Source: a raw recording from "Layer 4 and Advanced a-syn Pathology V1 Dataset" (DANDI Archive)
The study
Alpha-synuclein preformed fibrils, which seed Lewy-like aggregates, were injected into mouse primary visual cortex (V1), and neuronal calcium was imaged in vivo, in layer 4 at 3-6 months and in another mouse line at an advanced stage of pathology.

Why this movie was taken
It is one of many recordings made to follow V1 activity after injection. This is a spontaneous activity run in a live Scnn1a-Cre:GCaMP8s mouse 6 months after injection; the file does not say whether it got fibrils or was a control. GCaMP8s, mainly in layer 4 excitatory neurons, brightens when they fire; it does not label aggregates. Left: two-photon fluorescence, fixed contrast. Right: same field, dF/F above each pixel's 30th percentile in the clip, 0% (black) to +98% (white); fine speckle is noise, embossed edges are tissue motion. Raw rate 10 Hz; four frames averaged, so 0.4 s per frame and brief events are blurred. The 59.6 s clip is raw frames 1437-2036 of 3000, rigidly aligned, downsized and smoothed. Bleaching is uncorrected; scale, orientation and whether the mouse was awake are not given.

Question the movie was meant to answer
During a spontaneous activity run, which cells in this field change in calcium signal, when, and how are any changes distributed across cells and time?

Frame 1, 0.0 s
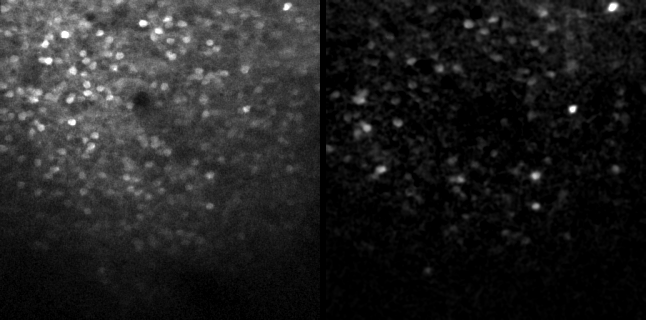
This is a sheet of layer 4 excitatory neurons in the visual cortex of a living mouse, and at this moment a sparse, scattered subset of them carries raised calcium. Layer 4 is V1's main thalamic input layer, where cells combine thalamic drive with recurrent excitation and local inhibition. When a neuron spikes, calcium enters through voltage-gated channels and GCaMP8s brightens, then dims as calcium is cleared, so the signal is a smoothed trace of firing. In a spontaneous run, activity reflects ongoing thalamic and cortical drive and brain state. The experiment asks whether that activity is altered after fibril injection, but this animal's treatment is unknown and aggregates are unlabelled.

Many somata are visible around a dark round gap, probably a blood vessel, yet only a few dozen rise clearly above their own baseline. The strongest are two well-separated cells on the far side of the vessel from the densest labelling; weaker ones are scattered, some in adjacent pairs. Many bright somata show little dF/F, so resting brightness probably reflects indicator level or resting calcium more than current firing. The dim end of the field yields too little signal to call its cells silent. One frame cannot tell rising from decaying transients.

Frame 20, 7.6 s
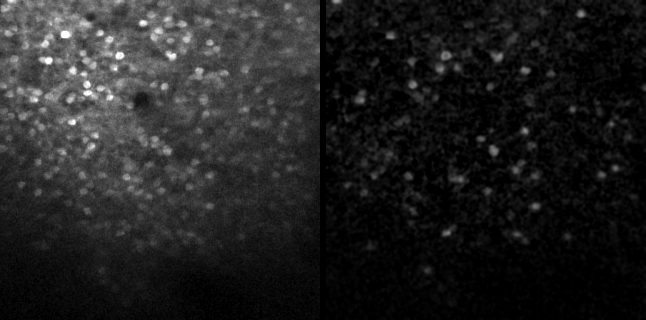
The layer 4 neurons take turns: the strongly active set turns over within seconds, with no travelling wave or burst of strong cells. The two strongest cells at the start have faded. The one nearer the vessel was already falling by 1.2 s, and the other stayed high to about 1.2 s before dropping. A neighbour of the latter rose as it fell, was strongest around 2.4-4.0 s and is now weak. A cell in the densely labelled region brightened by 1.2 s, was strong at 2.4 s and then declined over several seconds. In V1 neurons GCaMP8s halves in a median of about 0.14 s once a visual stimulus ends (PMC10060165), so these longer tails probably reflect continued, tapering spiking.

Beneath these episodes the whole field brightens briefly by 5-6%, at 2.8-3.2 s and again at 4.8 s. Resting somata and the surrounding neuropil rise together while the tissue stays in place, so shared input or arousal reaching many axons and dendrites is a good candidate; a non-neural brightness change, such as one in blood volume, is not excluded.

Staggered strong onsets suggest each cell has its own mix of thalamic and recurrent input. By 7.6 s, activity is spread over many modestly raised cells, including a touching pair below the vessel.

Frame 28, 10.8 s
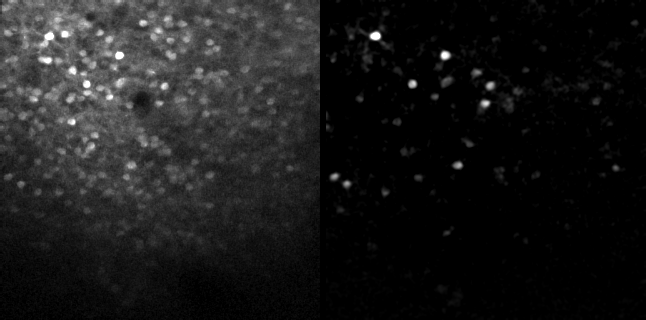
Individual layer 4 neurons still fire in staggered episodes, but from 10.0 s the tissue sits in a different position, so not every change is neural. A cell in the dense region jumps by 8.0 s and stays raised to 10.8 s, dipping slightly near 9.2 s; GCaMP8s alone should not hold calcium that high, so it probably keeps spiking. The neuron near the densely labelled edge that was strong at 2.4 s fires again, peaking at 8.8 s and fading over the next two seconds, while a dense-side cell beside the vessel peaks at 10.0 s.

At 10.0 s a new set appears at once, including a very strong cell with faint, probably dendritic processes and another close to the vessel. Together with this, the pattern of resting somata changes abruptly after tissue motion at 9.6 s and does not change back by 10.8 s. A shift in imaging depth therefore probably helps set which cells appear or vanish, and these onsets are less certain than earlier ones.

By 10.4-10.8 s somata and the signal between them have dimmed together, by roughly 6-8%. Depth shift could do this, but so could a drop in shared drive. The widespread modest activity described at 7.6 s was seen before the shift.

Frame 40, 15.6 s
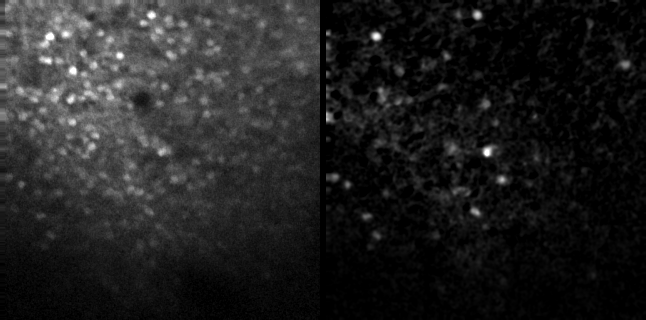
Layer 4 firing stays sparse and staggered, and the diffuse rise at 15.6 s mainly restores the field to its usual level. From 10.4 to 14.8 s resting somata and the neuropil between them stay several percent dimmer than before 9.6 s; by 15.6 s both are back near that level although the tissue remains displaced. Depth alone therefore does not explain the dip, and shared drive to axons and dendrites may have fallen and recovered, though a non-neural brightness change is possible. Blur at 15.6 s and dark somata within the brightening mesh show that motion still distorts the newest signals.

The very strong cell in the dense region stays near the display ceiling throughout, implying repeated spiking, while a second one that began near 8.0 s is at the ceiling to about 13 s and then falls. Their decline or persistence within one tissue position is more trustworthy than their first appearance. Cells beside the vessel decline more gradually. A cell farther from the vessel brightens weakly at 12.4 s, dips, then is strong from about 14.0 s; another below the vessel climbs from 13.2 s to its maximum at 15.6 s. Two neighbours near the field edge, which appeared with the displacement, stay raised until 14.8 s and then dim, so depth may explain them better than firing.

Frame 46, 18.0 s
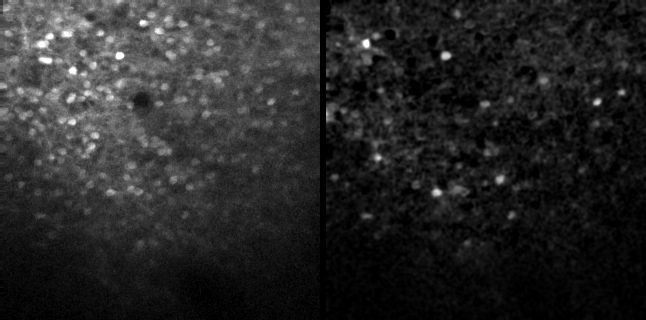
Individual layer 4 neurons keep handing over activity, while a field-wide rise begins at 17.6 s. One cell on the sparsely labelled side is faint at 16.0 s, abruptly strong by 16.4 s and still raised at 18.0 s, probably from a burst followed by continued spiking. The second strong dense-region cell of the last interval, which had fallen to a low point at 15.6 s, climbs again to strong by 17.2-18.0 s, so the same neuron probably resumes spiking gradually. The cell below the vessel fades from 16.0 s over about two seconds; because it outlasted the brightening at 15.6 s, its signal was probably mostly real firing.

In the dense region, a long-active cell fades as a close neighbour appears at 17.6 s and becomes very strong at 18.0 s, with faint, probably dendritic processes. Two other cells also brighten at 17.6-18.0 s. Resting somata and neuropil rise together by about 7-9%, and the somata stay sharp, so simple loss of focus is a poor explanation; shared input or arousal could drive both. A few somata do appear as dark holes and the tissue is still unsettled, so some motion probably contributes and synchrony remains uncertain.

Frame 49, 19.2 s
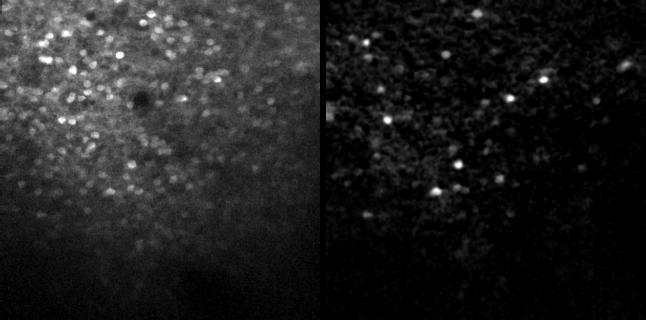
Four widely separated layer 4 neurons switch on almost together, a tighter clustering of onsets than most earlier handovers. Two lie on the sparsely labelled side of the vessel, one below it and one in the dense region. All are faint to moderate at 18.0-18.4 s, strong by 18.8 s and still high at 19.2 s, so each probably fires a burst and keeps spiking. A shared input could recruit them, but four cells could also coincide by chance.

The tissue moves again at 18.4-18.8 s, with dark holes at many resting somata that largely fill in by 19.2 s. The field does not settle back to its position before 9.6 s, so the cells that appear during this movement could owe part of their rise to it. The diffuse signal falls by about 8% from 18.4 to 19.2 s, through waning shared drive, the movement, or both. The new cells' large rise against that fall makes real firing more likely.

Older active cells decay separately: the strong cell near the sparse edge fades most, and the one with processes weakens slightly. A cell below the vessel dips at 18.4-18.8 s and recovers, perhaps through motion or renewed spiking.

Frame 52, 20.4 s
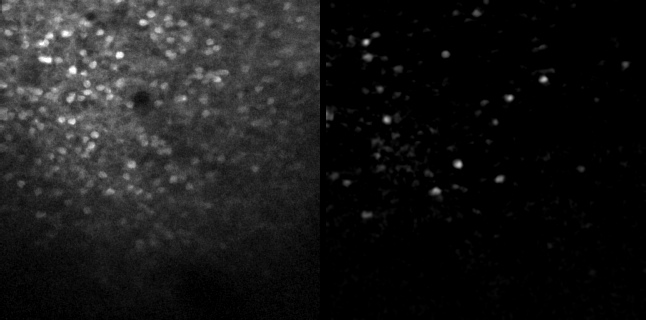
The layer 4 population is settling into a quieter state, with fading episodes outweighing new recruitment. The active cells beyond the vessel and the strong one in the dense region weaken steadily from 19.2 to 20.4 s, losing about half their rise in a second. Of the two strongest below the vessel, one falls similarly while the other holds up slightly better. In V1 neurons GCaMP8s halves in a median of about 0.14 s after a visual stimulus ends (PMC10060165), so spiking probably tapers at cell-specific rates, perhaps through adaptation, inhibition or waning input.

The diffuse signal drops further and is nearly gone across most of the field by 20.0 s, with somata and neuropil both 7-9% below their level at 19.2-19.6 s. Resting somata remain sharp and the tissue holds the same position through the drop, so neither defocus nor a further depth shift explains it well. Less shared drive to the neuropil is a better candidate, although a non-neural dimming remains possible. That background loss exaggerates the cells' decline somewhat.

Recruitment continues weakly: a dense-region cell rises by 19.6 s and is fading by 20.4 s. No new strong burst appears.

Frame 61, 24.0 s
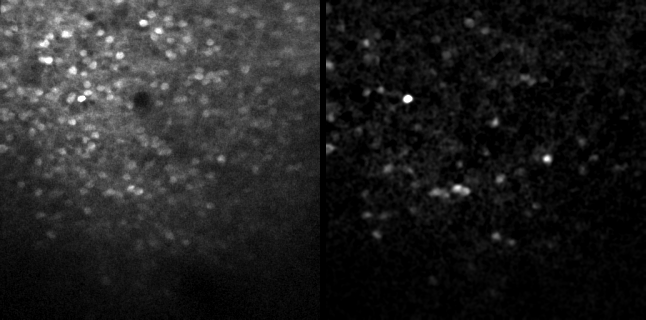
The layer 4 population's lull is brief: new cells take over one after another rather than in a shared burst. A dense-region neuron is weak at 21.6 s, strong at 22.4 s and at the display ceiling from 22.8 to 24.0 s. It probably keeps spiking, since calcium from one brief burst should have fallen clearly by then, but its peak cannot be read. A cell beyond the vessel follows, becoming strong at 23.2 s and remaining stronger than that at 24.0 s. Two touching cells below the vessel build from 22.8 s, perhaps through common input, though signal spill between neighbours could exaggerate their coupling.

Older episodes end at different rates: a dense-region cell and one beyond the vessel are weak by 21.6 s, while the strongest cell below the vessel fades until about 22.8 s. Another near the vessel rises by 21.6 s and tapers slowly.

The diffuse signal recovers from the lull by 21.6 s, as the tissue drifts partly back toward its earlier position, so both drive and depth could contribute there. A further rise of about 4% at 24.0 s is different: somata and neuropil brighten together while the tissue stays put, which favours shared neuropil input over another shift.

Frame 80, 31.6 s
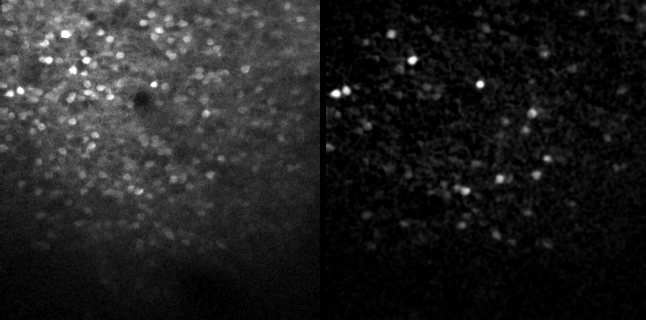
The layer 4 population goes through another quieter stretch and then recruits a loose cluster of neurons, mostly in the dense region. The ceiling-level cell fades steadily from 25.2 s and is weak by 28.0 s, so its spiking probably tapers. Meanwhile, only isolated cells take over: one beyond the vessel is strong at 26.4 s, and another, between the vessel and the nearest field edge, is at the display ceiling around 27.2 s and fading by 28.4 s. The whole field also brightens briefly by about 5% at 28.8 s with the tissue in place, so shared drive may rise just before the cluster.

By 29.2 s a cell beside the vessel and one at the densely labelled edge are strong, although slight motion accompanies their onset; two more dense-region cells join by 30.4 s. The edge cell's neighbour follows about a second later, strong by 30.4 s and strongest at 31.2-31.6 s, a lag that signal spill alone would not explain. Staggered onsets suggest shared drive reaching cells with different thresholds, although chance remains possible.

At 30.4 s one neuron shows a long process, probably a dendrite invaded by back-propagating spikes. The process dims by 31.6 s while the soma stays high, perhaps because thin dendrites clear calcium faster, though a small depth shift could also hide it. Another cell beyond the vessel has by then switched on.

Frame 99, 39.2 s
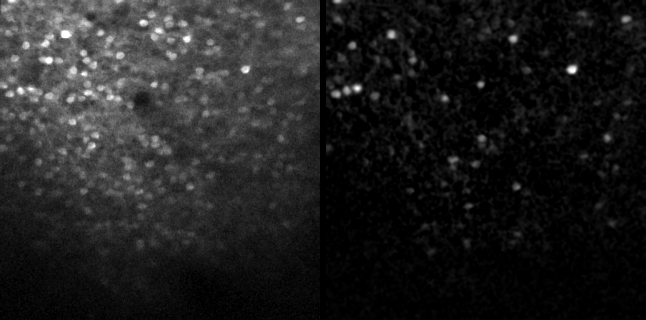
The loose cluster of layer 4 neurons from the last interval comes apart cell by cell, so whatever recruited it does not end in a shared shut-off. The dense-region cell and the one beside the vessel stay at the display ceiling to about 34.8 s. Both then fall, but the first stays at a moderate level while the second recovers at 36.8-37.6 s and is weak by 39.2 s, so spiking probably ends on cell-specific schedules.

At the densely labelled edge, a third neuron beside the active pair is faint at 32.8 s and strong from 36.4 s as the outermost cell weakens. Its opposite course argues against signal spill; local excitation could recruit it, but so could separate inputs.

Beyond the vessel, one cell is strong at 32.8 s, drops, then fires hard again from 37.6 s, just after another cell there switches on abruptly at 37.2 s. A cell near the far edge turns on by 34.0 s and fades by 36.8 s.

The diffuse signal rises by about 5-6% at 35.2 and 38.0 s and falls between. Nearly all resting somata brighten with the neuropil while the tissue stays in place, so these rises look like shared drive rather than depth shifts, although a non-neural brightness change is not excluded. The rebounding cell far exceeds and outlasts the second rise, so it probably really fires.

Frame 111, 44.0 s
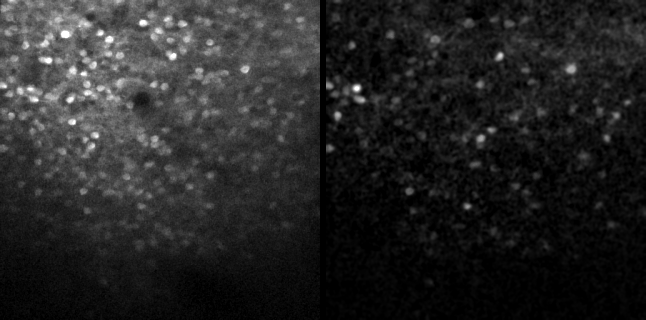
Layer 4 activity continues as separate episodes, now with two clearly different durations. A cell beyond the vessel and another just on its dense side are strong at 41.6 s but weak by 42.4 s, close to the decay expected after one brief burst, although motion at 42.0-42.4 s may sharpen their fall. Longer episodes probably need continued spiking: the rebounding cell beyond the vessel tapers over about three seconds, and at the densely labelled edge the third neuron stays very strong through 44.0 s while its two partners fade. That separation strengthens the case that the trio was not locked to one shared drive. A fourth neuron near them has a separate episode from 40.0 to about 43 s.

Between the vessel and the nearest field edge, a neuron is weak at 41.6 s, strong at 42.4 s and at the display ceiling at 42.8 s before tapering. Two neighbours below the vessel brighten by 44.0 s.

The diffuse signal rises by about 5-6% near 41.6 s, drops, and returns at 43.6-44.0 s. At 44.0 s the tissue is well in place, somata stay crisp and brighten with the neuropil, and the rise is strongest beyond the vessel, so shared or regional input is more likely than a depth shift. The pair's rise and the rebounding cell's slight recovery may partly ride on it.

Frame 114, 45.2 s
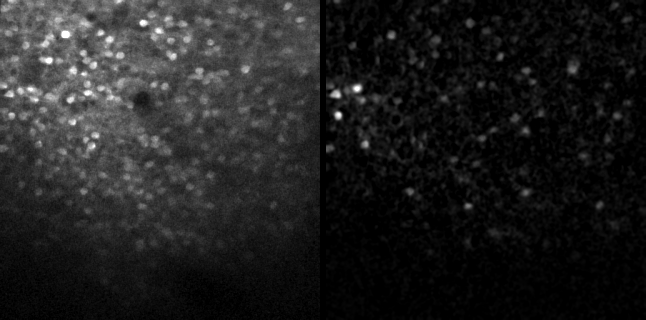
Layer 4 activity shifts toward the densely labelled edge, where cells rise one after another while most stronger episodes elsewhere wane. The third neuron of the old trio stays very strong throughout, so it probably keeps spiking. A close neighbour, active earlier from 40.0 s and dipping at 43.6 s, is strong again by 44.4 s and stays so. The outermost member of the old trio, which had faded, is weak at 44.4 s and strong again by 45.2 s. A fourth cell a little farther off brightens last. These neurons are thus partly being re-recruited; local excitation could do this in turn, but separate inputs would look the same.

Beyond the vessel, the rebounding cell and the neuron near the closest field edge are still raised at 44.4 s, then fade. The pair below the vessel declines over the same second. The diffuse signal is already falling by 44.4 s and is back down by 44.8 s, with slight motion but no return from a displaced position, so brief shared drive is probably ending. Because the pair briefly outlasts the start of that fall, it probably did fire, although the shared rise may have inflated its peak. The edge cells' rise against the falling background likewise favours real firing.

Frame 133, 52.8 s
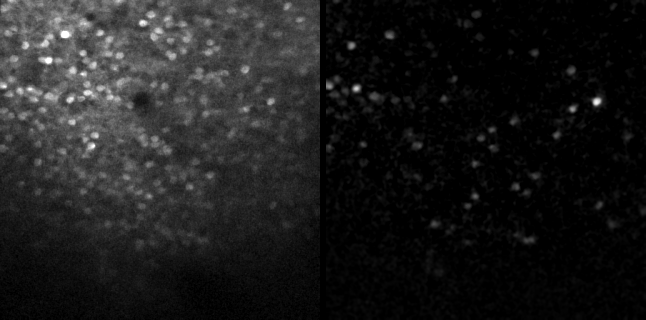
Layer 4 firing moves away from the densely labelled edge, and the strongest new episode is beyond the vessel. The edge group ends cell by cell: one neuron drops from very strong to weak by 46.4 s, while its outermost strong neighbour stays high then and wanes by 48.8 s. The third strong cell, farthest in from the edge, also weakens but recovers to strong by 51.6 s. Its neighbours do not follow, so it probably resumed spiking on its own rather than through shared drive or refocusing.

Beyond the vessel, the neuron that fired abruptly at 16.4 s begins a second, longer episode: it is barely raised at 47.6 s, strong by 48.8 s, climbs, and is near the ceiling at 52.8 s. The same cell can therefore produce both a short and a sustained episode. Nearby neurons brighten only later, at 51.6-52.8 s; shared input is possible, but so is chance. Another cell is moderately raised from 50.4 s for about a second, then falls.

The diffuse signal stays mostly low and somata stay sharp, so these changes probably reflect firing. The many weakly raised cells below the vessel are less certain.

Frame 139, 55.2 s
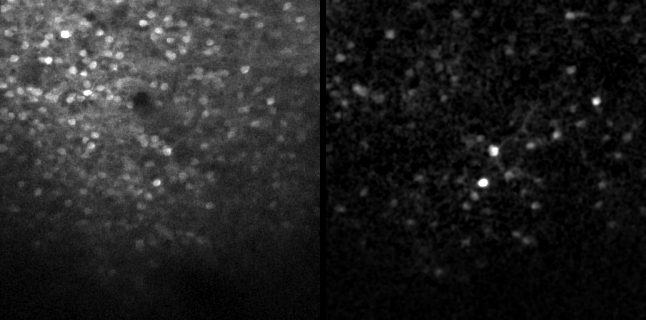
Two neighbouring layer 4 neurons below the vessel now dominate the field, but they get there differently. The one nearer the vessel is weakly raised at first, brightens at 54.0 s, hovers, and is very strong only at 55.2 s, as if its spiking builds. The other is barely detectable at 54.0 s, strong at 54.4 s and at the display ceiling from 54.8 s, so it probably starts with an intense burst and keeps firing. They could share an input that recruits them at different thresholds, though chance overlap remains possible. A faint line running from the first cell may be its dendrite.

Beyond the vessel, the strong cell stays high throughout while its close neighbour fades by 54.0 s. The strongest cell at the densely labelled edge also wanes.

Diffuse signal appears below the vessel at 53.6 s and is field-wide by 54.8-55.2 s, when resting somata and neuropil are both about 6% brighter than at 53 s. The slight motion at 53.2 s has passed and the tissue is in place, so shared neuropil drive is a better explanation than a depth shift. It can lift weak cells, so their rises remain uncertain; the pair's far larger rises probably reflect firing.

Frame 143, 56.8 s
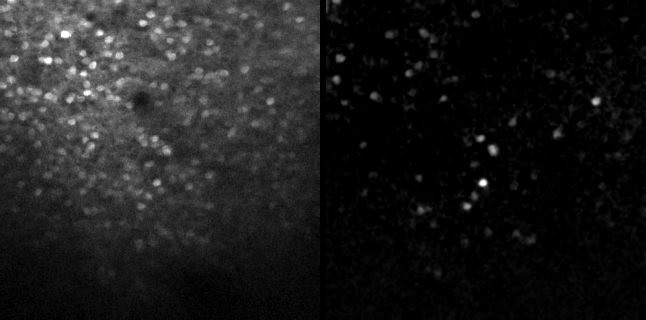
The two layer 4 neurons below the vessel now part ways. The one farther from it stays at or near the display ceiling through 56.8 s, so it probably keeps spiking, while the one nearer the vessel dims steadily from 55.6 s to a moderate level. That slow fall suggests tapering spiking rather than an abrupt stop. If a shared input recruited them, it did not set a common ending. The possible dendrite is largely lost by 55.6 s, before its soma dims much, perhaps through faster calcium clearance.

The diffuse signal drains away from 56.0 s and is nearly gone by 56.8 s, with somata and neuropil falling together by about 8%. The tissue stays in place as it goes, so waning neuropil drive is more likely than a change of depth, though a non-neural dimming is possible. Several weak cells go with it, so their rises remain doubtful. The pair outlasts it, supporting real firing. A neighbour on the vessel side of the fading cell and another below the pair brighten against this fall, probably new, modest spiking. Beyond the vessel, the long-active cell remains strong and only begins to weaken.

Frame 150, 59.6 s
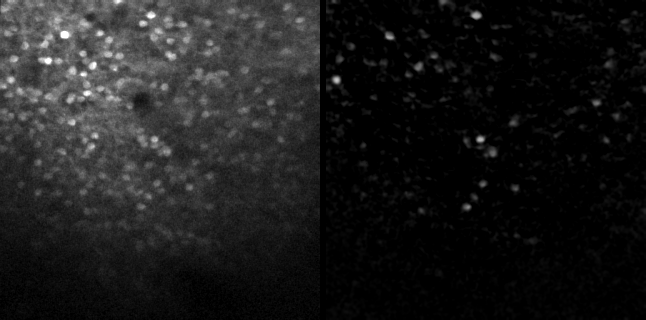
Layer 4 activity hands over again: the neuron on the vessel side of the fading cell takes the lead. It climbs from moderate to the display ceiling by 57.6 s, stays near it at 58.4 s, then wanes. It outlasts the small diffuse rise at 57.6-58.4 s, so its modest spiking probably grew into a strong episode. The former ceiling-level cell fades from 57.6 s over about two seconds. Beyond the vessel, the long-active cell holds until 57.6 s and is weaker by 58.4 s, while a cell nearer the vessel rises briefly.

At the densely labelled edge, one neuron strengthens by 57.6-58.4 s and stays raised; a separate dense-side cell becomes strong at 58.8-59.6 s while the background is low, favouring firing. Streaks at 59.6 s indicate motion, so weak late rises are doubtful.

Across the minute, strong activity comes as sparse, staggered episodes lasting one to several seconds, with no convincing synchronous burst of strong cells. Superimposed are brief field-wide rises of roughly 4-9%, most with the tissue in place, which may reflect shared drive. Without treatment identity, none of this can be tied to pathology.

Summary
Layer 4 excitatory neurons in V1 combine thalamic input, recurrent excitation and inhibition. Spiking admits calcium, so GCaMP8s gives a smoothed trace of firing. Here a sparse, changing subset of cells was active throughout. Two strong cells beyond the vessel at 0.0 s faded within seconds as others took over. At 10.0 s the tissue shifted and stayed displaced, easing only from about 21 s. One dense-region neuron was at the display ceiling from 8.0 to about 13 s, another from 10.0 to about 16 s, and four scattered cells rose nearly together at 18.8 s. After a lull near 20.4 s, a dense-region cell reached the ceiling at 22.8-24.0 s. A loose cluster formed by 31.6 s and ended cell by cell. Cells at the densely labelled edge rose in turn at 44.0-45.2 s, some for a second time; activity moved beyond the vessel by 52.8 s, and neighbours below it dominated at 54.4-58.4 s. Long episodes probably reflect sustained, tapering spiking. Brief field-wide rises of 4-9% recurred. Many, including those near 3, 4.8, 24, 28.8, 35, 38, 44 and 55 s, came with the tissue in place and probably reflect shared drive; those near 10, 15.6 and 18 s were mixed with motion.

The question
The movie answers this partly. Individual cells across the dense region, its edge, the vessel's surroundings and the sparser side change at staggered times, mostly for one to several seconds. Neighbours sometimes overlap but often start or stop separately (29.2-39.2 s, 54.0-58.4 s). The clearest cluster of strong onsets, four cells at 18.4-18.8 s, coincides with motion and could be chance. I saw no convincing synchronous burst of strong cells, but somata and neuropil share small field-wide rises lasting about a second. Strong cells that rise or persist while the background falls are the clearest evidence (18.8-19.2, 44.8-45.2, 56.4-58.4 s). Onsets at 10.0 s and other weak changes remain ambiguous, dim regions cannot be called silent, and spikes, exact onsets and any effect of fibrils cannot be determined.

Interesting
1. Episode durations differ: two cells fade within about a second after 41.6 s, whereas others last several seconds, and one neuron beyond the vessel was active for about two seconds at 16.4 s and nearly ten from 48.8 s. Differences within one cell point to firing pattern rather than indicator level. Confidence is moderate for the durations and low for the cause, because the early episode falls while the tissue is displaced. Cell-attached recording with imaging, and repeated runs of the same cells, would test it.

2. Neighbours at the densely labelled edge become active in turn (29.2-36.8 and 44.0-45.2 s), and two of the same cells take part again, suggesting local recruitment or shared input with different thresholds. Confidence is low, because chance and signal spill remain. Neuropil-corrected traces compared with time-shuffled data, then single-cell optogenetic stimulation, would test it.

3. Field-wide rises of 4-9% recur in somata and neuropil together. Arousal or locomotion could raise neuropil activity and also move the brain; in awake mouse visual cortex, global haemodynamic fluctuations follow pupil diameter (PMC4922613), so blood volume is a non-neural alternative. I am confident that the rises recur and that depth shift does not explain most of them, but only moderately that they are neural. Pupil and running records, with a calcium-insensitive reference fluorophore or volumetric imaging, would separate the causes.

